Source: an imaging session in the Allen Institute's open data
# When a mouse stops running, a small group of shallow inhibitory cells slowly turns on

This mouse was supposed to lick for water whenever a picture changed. It answered none of the 346 changes that could have earned a drop. Instead it spent the hour running, stopping and running again while the pictures flashed on. That left an unusually clean view of what the inhibitory cells of visual cortex do when the stimulus routine stays the same and the animal's state moves.

Stillness turned out to have stages. Within a few seconds of a stop, the three quarters of inhibitory cells that favour running went quiet, and the local network began to ring at about 3.5 cycles per second. Over the following minute the ringing grew, and a small group of cells, most of them near the cortical surface, climbed to several times their usual running level. A cortex that has rested for five seconds and one that has rested for fifty differ in which inhibitory cells are active.

## The circuit and the experiment

Inhibitory neurons in primary visual cortex divide their work. Parvalbumin cells inhibit the cell bodies of excitatory neurons, and somatostatin cells inhibit their dendrites. VIP cells mainly inhibit other inhibitory cells. Neurogliaform cells, common in layer 1, spread a slow inhibition over the dendritic tufts where input from thalamus and higher cortex arrives. Which of these classes is active helps decide which inputs the cortex listens to.

In this five-month-old male, inhibitory neurons of all classes carried the calcium indicator jGCaMP8s. The recording followed 363 cell bodies for 75 minutes, about 11 times a second, in eight planes 400 µm wide and 38 to 288 µm deep, spanning layer 1 and layer 2/3. It carries no molecular labels, so every cell-type name attached to these cells below is a guess. Activity is given as ΔF/F, the fractional rise in fluorescence above baseline.

Eight natural images appeared for 250 ms every 750 ms, each repeating several times before another replaced it. There were 351 changes, five with free water, and 182 flashes were omitted. By the protocol, these images were the mouse's second set, introduced in an earlier session. Five minutes of grey screen came before and after, and a 30-second film shown ten times closed the session. Visual responses began within about 50 ms of image onset.

The mouse licked only in a few scattered bouts, and no lick followed the free water; the records do not say why. It ran for 57% of the hour, typically at 9.5 cm/s. Besides many brief stops it made 15 pauses lasting 31 to 162 seconds, all but two after the 25th minute.

## Most cells follow running within seconds

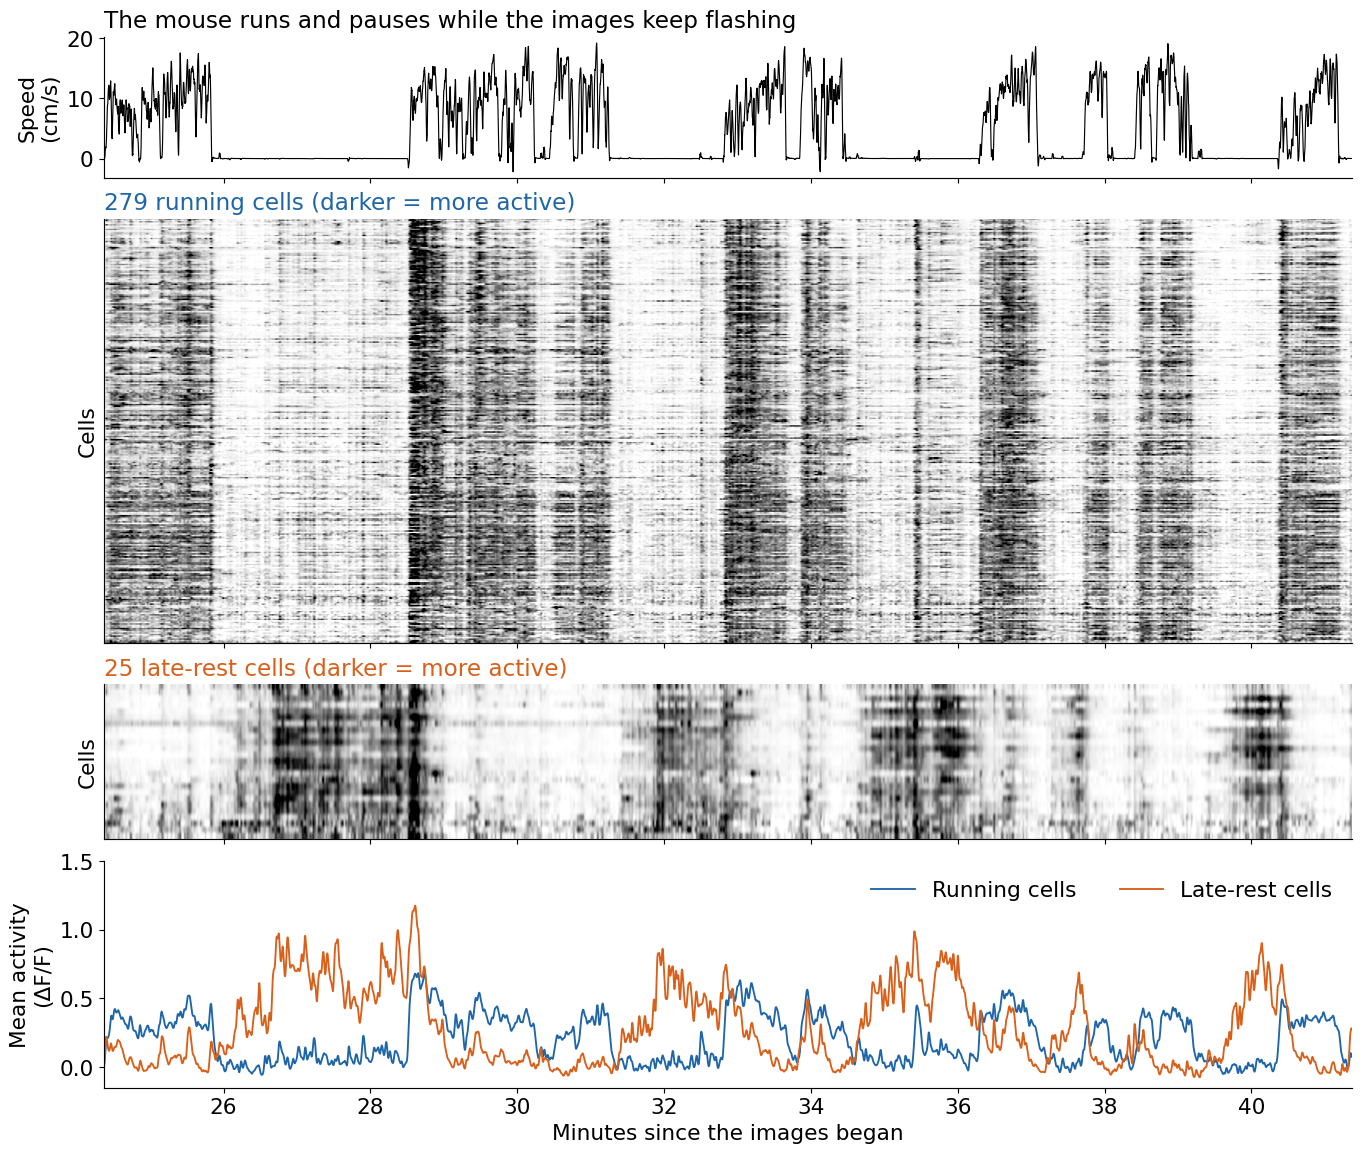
The figure shows 17 minutes of steady flashing, during which the inhibitory population switches almost as a block. Of the 363 cells, 279 (77%) were more active during running, with a median correlation to running of 0.49. These running cells averaged 0.33 ΔF/F before a stop and 0.04 late in the pause, and they completed half of that fall in about 2 seconds. The decay of the indicator contributes to this time, so their firing may drop faster still. Only 38 cells (10%) preferred stillness.

This much is expected. During visual stimulation, locomotion raises the activity of VIP, somatostatin and parvalbumin cells alike (Pakan and colleagues, 2016). The likely causes are acetylcholine and noradrenaline released during movement, together with stronger excitatory drive.

## A shallow minority takes half a minute to rise

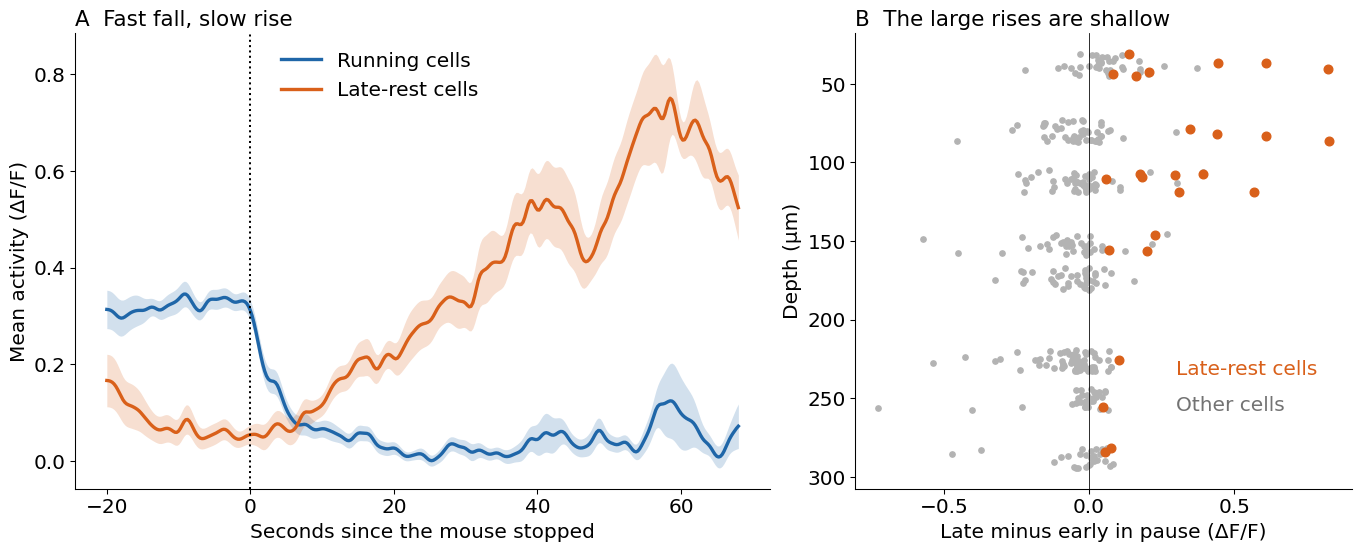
Twenty-five cells (7%) were reliably more active late in a pause than either early in it or during the preceding run. Call them late-rest cells. They averaged 0.08 ΔF/F during that run, and still 0.08 between 2 and 10 seconds after the stop. From 20 seconds onward they averaged 0.39, and in the few pauses that lasted a minute they reached about 0.65 (panel A; shading is the standard error across pauses). These values come from pauses that played no part in choosing the cells. The rise appeared in 13 of the 15 pauses, failing only in the two shortest.

The cells reached half their final level about 32 seconds after the stop, with an uncertainty range of 22 to 38 seconds. In the six pauses longer than a minute it took 24 seconds. Either way they rose roughly ten times more slowly than the running cells fell. Between the two lies a lull, roughly 5 to 15 seconds after the stop, when neither group is very active.

Late-rest cells made up 12% of the cells at 38 to 112 µm (18 of 152), in and just beneath layer 1, and 3% of those deeper down (7 of 211). The shallow ones rose by 0.37 on average, and the four below 200 µm by only 0.07 (panel B). They form the far end of a continuous distribution, so the count of 25 depends on where the line is drawn.

The rise belongs to the cells. It was 15 times larger in their bodies than in the surrounding neuropil, the mesh of labelled axons and dendrites, and it survived full subtraction of that background in all 25. It appeared both in cells that brightened and in cells that dimmed as the focus drifted. Recordings shifted in time against the behaviour yielded 0.1 such cells on average.

The simplest mechanism would be that running cells inhibit late-rest cells and release them at each stop. The timing argues against that as the whole story, because release should be nearly complete within ten seconds. Nor does running shut them off at once. At the end of the nine longest pauses they tended to rise further, from 0.43 to 0.55, and were still at 0.27 ten seconds into the run.

Rest is also not their only trigger. In 28 minutes of running well clear of any long pause, they surged 14 times, briefly reaching about 0.55. Running cells surged with them, and during such running the two groups correlated at 0.55. The groups are opposed across states but appear to share a fast excitatory drive.

One guess for the slow rise is that it follows fading neuromodulator tone as the animal grows drowsy, although that would not explain the surges. Bugeon and colleagues (2022) found that one neurogliaform subtype and a putative layer 1 type of VIP cell are most active in still, synchronised states, as are parvalbumin basket cells and some somatostatin cells. Across subtypes, such a preference went with expression of inhibitory acetylcholine receptors. Depth makes the first two the more plausible identities for the late-rest cells.

## The resting network rings at about 3.5 Hz

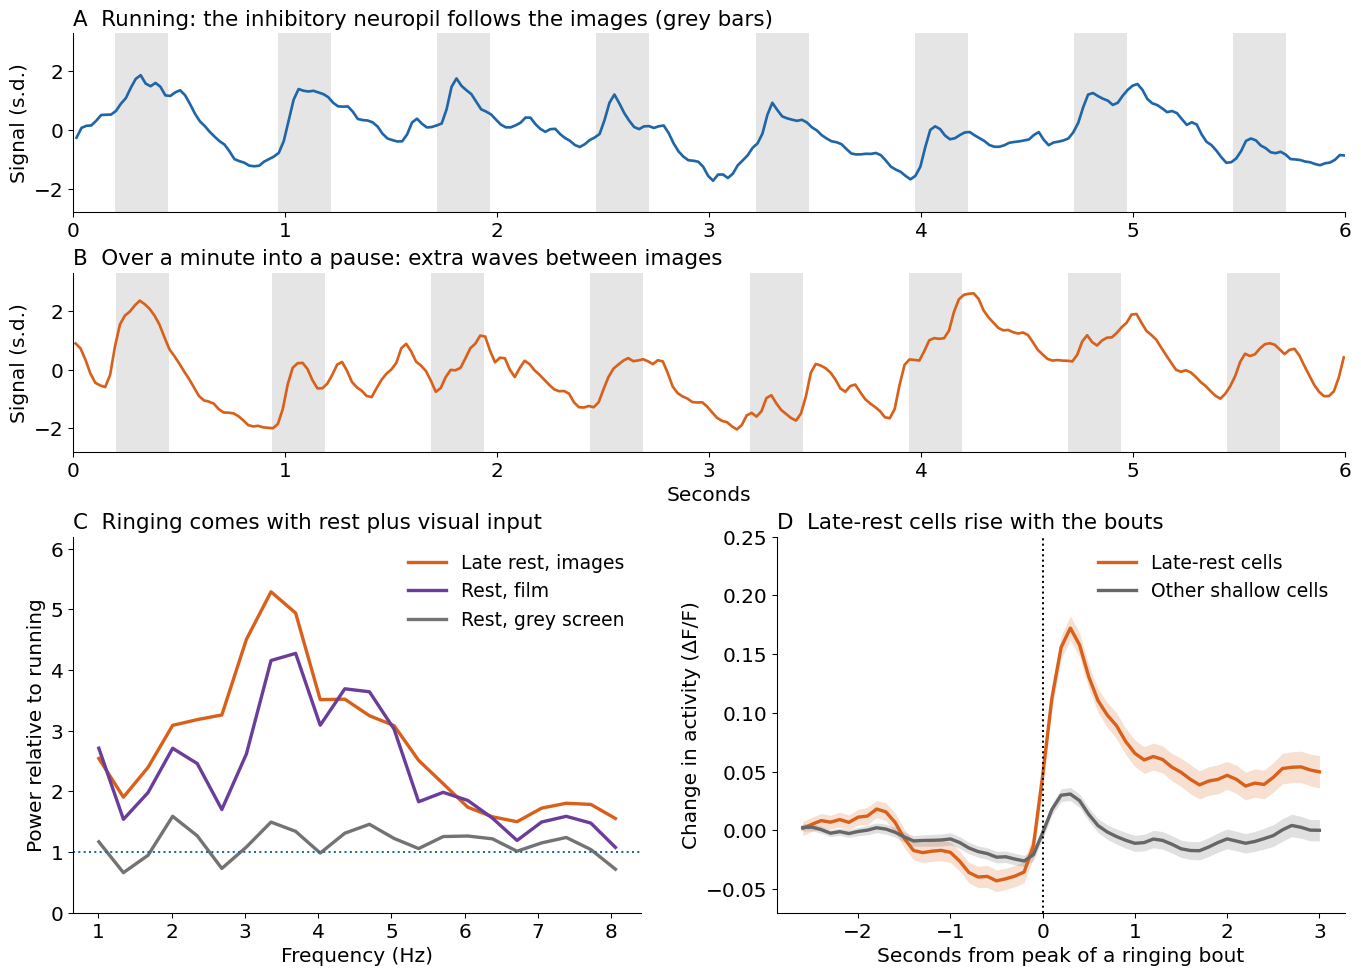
During running, the inhibitory neuropil rose with each image and fell in each gap (panel A). Deep into a pause it often produced extra waves (panel B). On average, a peak 0.31 seconds after image onset was followed by an echo at 0.59 seconds, when the screen was blank. Running abolished the echo. The excess fluctuation at rest was broad, spanning about 2 to 5 Hz, and reached five times the running level near 3.5 Hz (panel C). That peak looks sharper than the rhythm is, because the flashes add power on either side of it during running.

This ringing was brief and strongly damped. A typical bout lasted 0.5 to 0.7 seconds, or about two cycles. Strong bouts came 11.5 times a minute once a pause was more than 25 seconds old, against 0.1 times a minute during running. Power in the ringing band doubled within four seconds of a stop and later reached 3.8 times the running level.

Stillness alone was not enough. The resting mouse produced only 0.4 bouts a minute in front of a grey screen, but 6.4 a minute in front of the film. The film has no regular flashes, so the ringing is more than a harmonic of the flash rate. Arousal may have differed between these periods. Yet even within a pause, omitting a single image cut the ringing power by more than half. The resting circuit behaves like a bell that needs to be struck.

Brain movement is an unlikely source. Movement should brighten some cells and dim others, whereas 97% of cell bodies fluctuated in the same direction as the neuropil. Breathing would also have continued during the grey screen.

Electrical recordings have described a visually evoked 3 to 5 Hz oscillation in mouse visual cortex (Einstein and colleagues, 2017) and tied this alpha-like rhythm to the loop between cortex and thalamus (Nestvogel and McCormick, 2022). The ringing here is probably its imprint on inhibitory cells, although no electrode was present to confirm that.

## Late-rest cells rise with the ringing

Ringing in the deepest planes tracked the activity of the late-rest cells, most of which lie over 100 µm higher. The two correlated at 0.42 even after allowing for the time since the stop, whereas chance stayed within about 0.12. Across 180 bouts, late-rest cells jumped by 0.17 ΔF/F, while their neighbours at the same depths rose by only 0.03 (panel D).

The jump peaked 0.3 seconds after the ringing was strongest, but so did the fluorescence of the deep neuropil itself, so the delay does not show which drives which. Thalamic bursts reaching layer 1 could excite the cells. So could rebound from the silent phase of each cycle: putative neurogliaform cells fire a strong rebound after the silent periods of sleep (Machold and colleagues, 2023).

Ringing is not their only input. Its first doubling after a stop left them unmoved, and only its later growth, half complete at about 22 seconds, roughly matched their rise. With a grey screen and almost no ringing they still held about half their late-rest level. Rest made little difference there, however: 0.26 against 0.19 during running in the opening five minutes. The large slow climb may therefore need visual input as well as stillness.

## Image changes register although the mouse does not answer

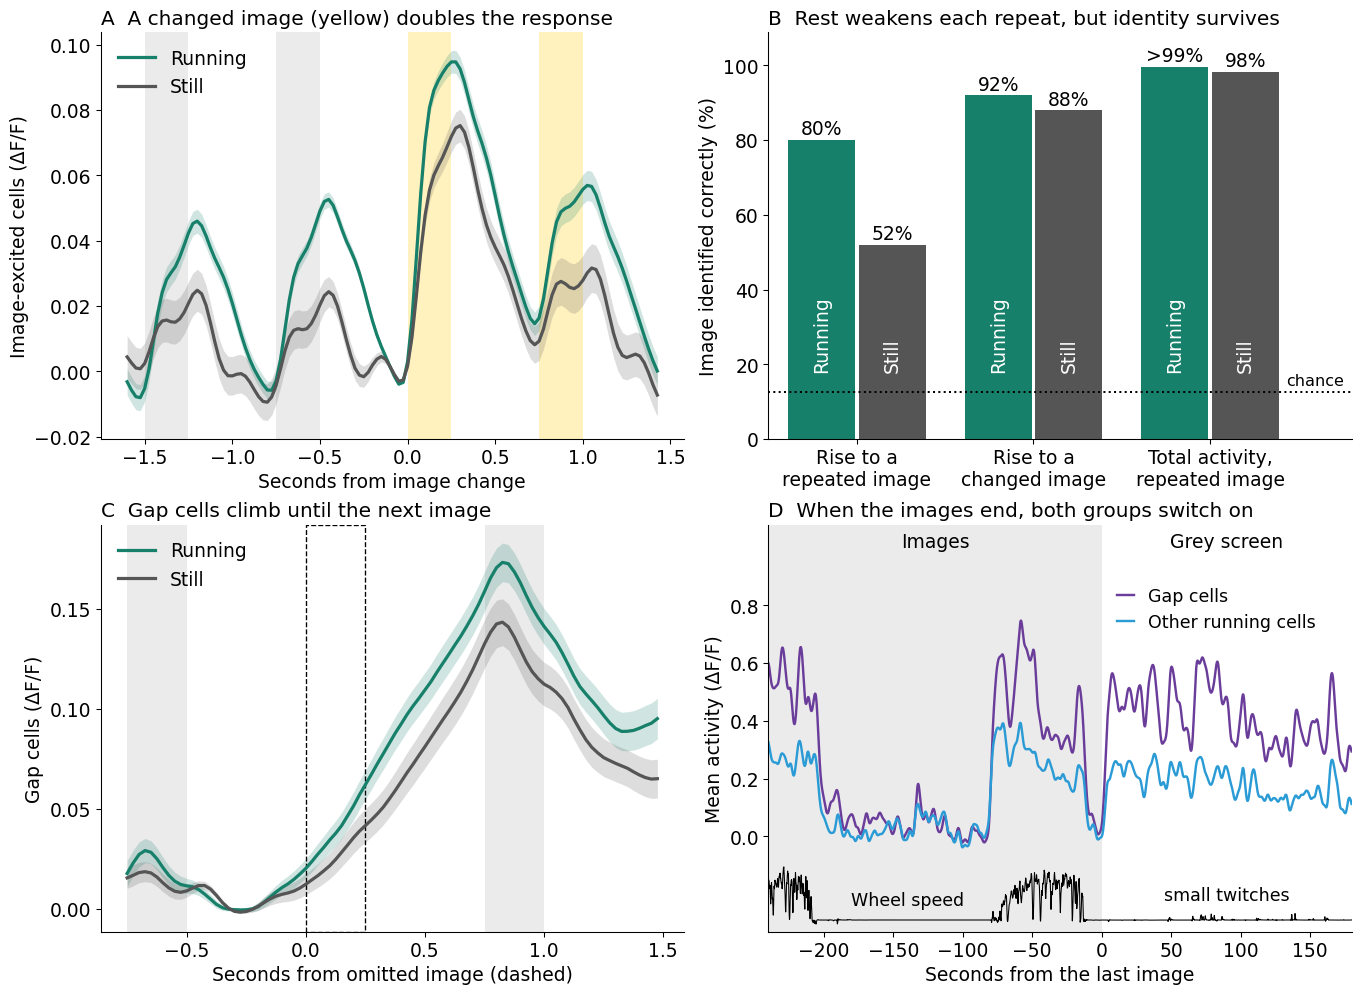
Repeated images excited 228 cells (63%) and suppressed 60 (17%). Excitation was more common with depth, reaching 49% of cells in the upper three planes and 79% in the lower three.

When the image changed, 217 cells (60%) responded more strongly than to the preceding repeat, and none responded significantly less. With the neuropil fully subtracted, about half the cells remained excited and about 40% preferred the change. Among image-excited cells the response grew from 0.047 to 0.092 ΔF/F during running, and from 0.027 to 0.069 at rest (panel A). Rest thus cut the response to a repeat by about 40%, but left the extra response to a change nearly intact, at 0.041 against 0.045. That extra response was gone by the second showing. Licking and reward cannot explain it, and the mouse did not slow down at changes. The probable mechanism is adaptation of image-specific excitatory inputs, with a change recruiting rested ones.

The information added by each flash followed the same pattern (panel B). The rise in activity at a single held-out flash identified a repeated image 80% of the time during running and 52% at rest, where chance is 12.5%. For a changed image the scores were 92% and 88%. Part of that sparing is a ceiling effect, since groups of only 50 cells scored 54% and 42% on changed images.

Yet the resting population did not lose track of the picture. Its total activity, which includes calcium accumulated over earlier showings, identified a repeated image 98% of the time at rest and over 99% during running. Rest weakened each repeat's contribution but left the images distinct.

The timing gives no reason to blame that weakening on the late-rest cells. Accuracy from a single rise had already dropped to 54% in the first 15 seconds of a pause, before those cells had climbed much, and it slipped only to 49% later. The loss goes with the fast fall of the running cells.

## Many running cells climb when an image is withheld

When a flash was omitted, activity rose in 135 cells (37%) and fell in 118. The cells that rose, here called gap cells, made up 49% of the upper three planes and 28% of the lower three. Of the 135, 124 were also running cells and just one was a late-rest cell. A missing flash and prolonged rest therefore recruit almost entirely separate cells at the same depths.

Gap cells began climbing about 0.3 seconds before the missing image was due, as they do in ordinary gaps, and turned down only when the next image arrived (panel C). They climbed by 0.14 ΔF/F across the omission during running and by 0.11 at rest. This resembles the ramping of VIP cells between familiar images (Garrett and colleagues, 2020). Here it occurred with a second image set and without any task performance. Because it starts before anything has gone wrong, it need not signal surprise. Nitzan and Buzsáki (2025) drew a similar conclusion from spike recordings. A plausible circuit is steady excitation, interrupted at each flash by inhibition from image-driven neighbours such as somatostatin cells.

The end of the images brought a much larger rise (panel D). Gap cells had averaged 0.04 during the last long pause and 0.44 during the last run. The mouse then stopped, and the cells fell quiet. About 12 seconds later the images ended, and within five seconds the cells were back at their running level. They averaged 0.48 over the next 100 seconds without any running. The more a cell rose in single omissions, the more it tended to rise now, with a rank correlation of 0.53.

But this single event was not confined to gap cells. Activity rose in 87% of all cells, and the other running cells went from 0.02 to 0.21, close to their own running level of 0.26. The wheel also twitched about four times as often as in the last long pause. Arousal could therefore explain the step as well as release from the images could. During the opening grey screen, resting gap cells averaged only 0.16, against 0.36 when running, so removing the images does not by itself restore their running level.

## Activity is dense, and the exceptions sit in layer 1

Almost no cell ignored everything shown. The flash cycle modulated 348 of the 363 cells, and the film drove repeatable activity in 345. Many of these effects are small, some may be borrowed from the neuropil, and wholly silent cells would probably have escaped detection.

Tuning was broad. Although 76% of cells distinguished among the images, the typical excited cell responded to seven of the eight. Its sparseness was 0.24, on a scale where 0 means equal responses to all images and 1 means a response to only one. The typical cell produced 4.4 large calcium events a minute, about 0.43 ΔF/F high and 1.5 seconds wide, which probably reflect surges of many spikes. At any moment, 55% of cells stood above their noise level during running and 29% at rest. Such density fits cells that pool input from many differently tuned excitatory neighbours.

Six cells stood out for rare, very large bursts on a quiet baseline. Five lay at 38 µm and the sixth at 80 µm. The burstiest reached 3.4 ΔF/F. Of its 45 large peaks during the images, 39 came more than 35 seconds into a pause, a condition that filled only 14% of the hour. It burst in too few pauses to count among the late-rest cells, and may be a version of them with a higher threshold. At the opposite extreme, one cell at 174 µm repeated its response to the film with a correlation of 0.82 between showings, against 0.28 for the typical cell.

## What this session adds

In this one mouse, watching flashed images, the inhibitory network changed on two timescales after a typical stop. Within a few seconds the running cells withdrew and visually triggered ringing appeared. Over about half a minute the ringing strengthened and shallow late-rest cells joined in. Treating all stillness as one state would average these stages together, and short pauses would miss the second.

Neither pupil size nor brain potentials were available, so drowsiness remains an interpretation, and partial eye closure could contribute to the weaker responses at rest. Excitatory cells were not recorded. If the late-rest cells are neurogliaform, their likely effect is to damp input to dendritic tufts progressively as rest continues. Learning their molecular identity would be the first test of that guess.

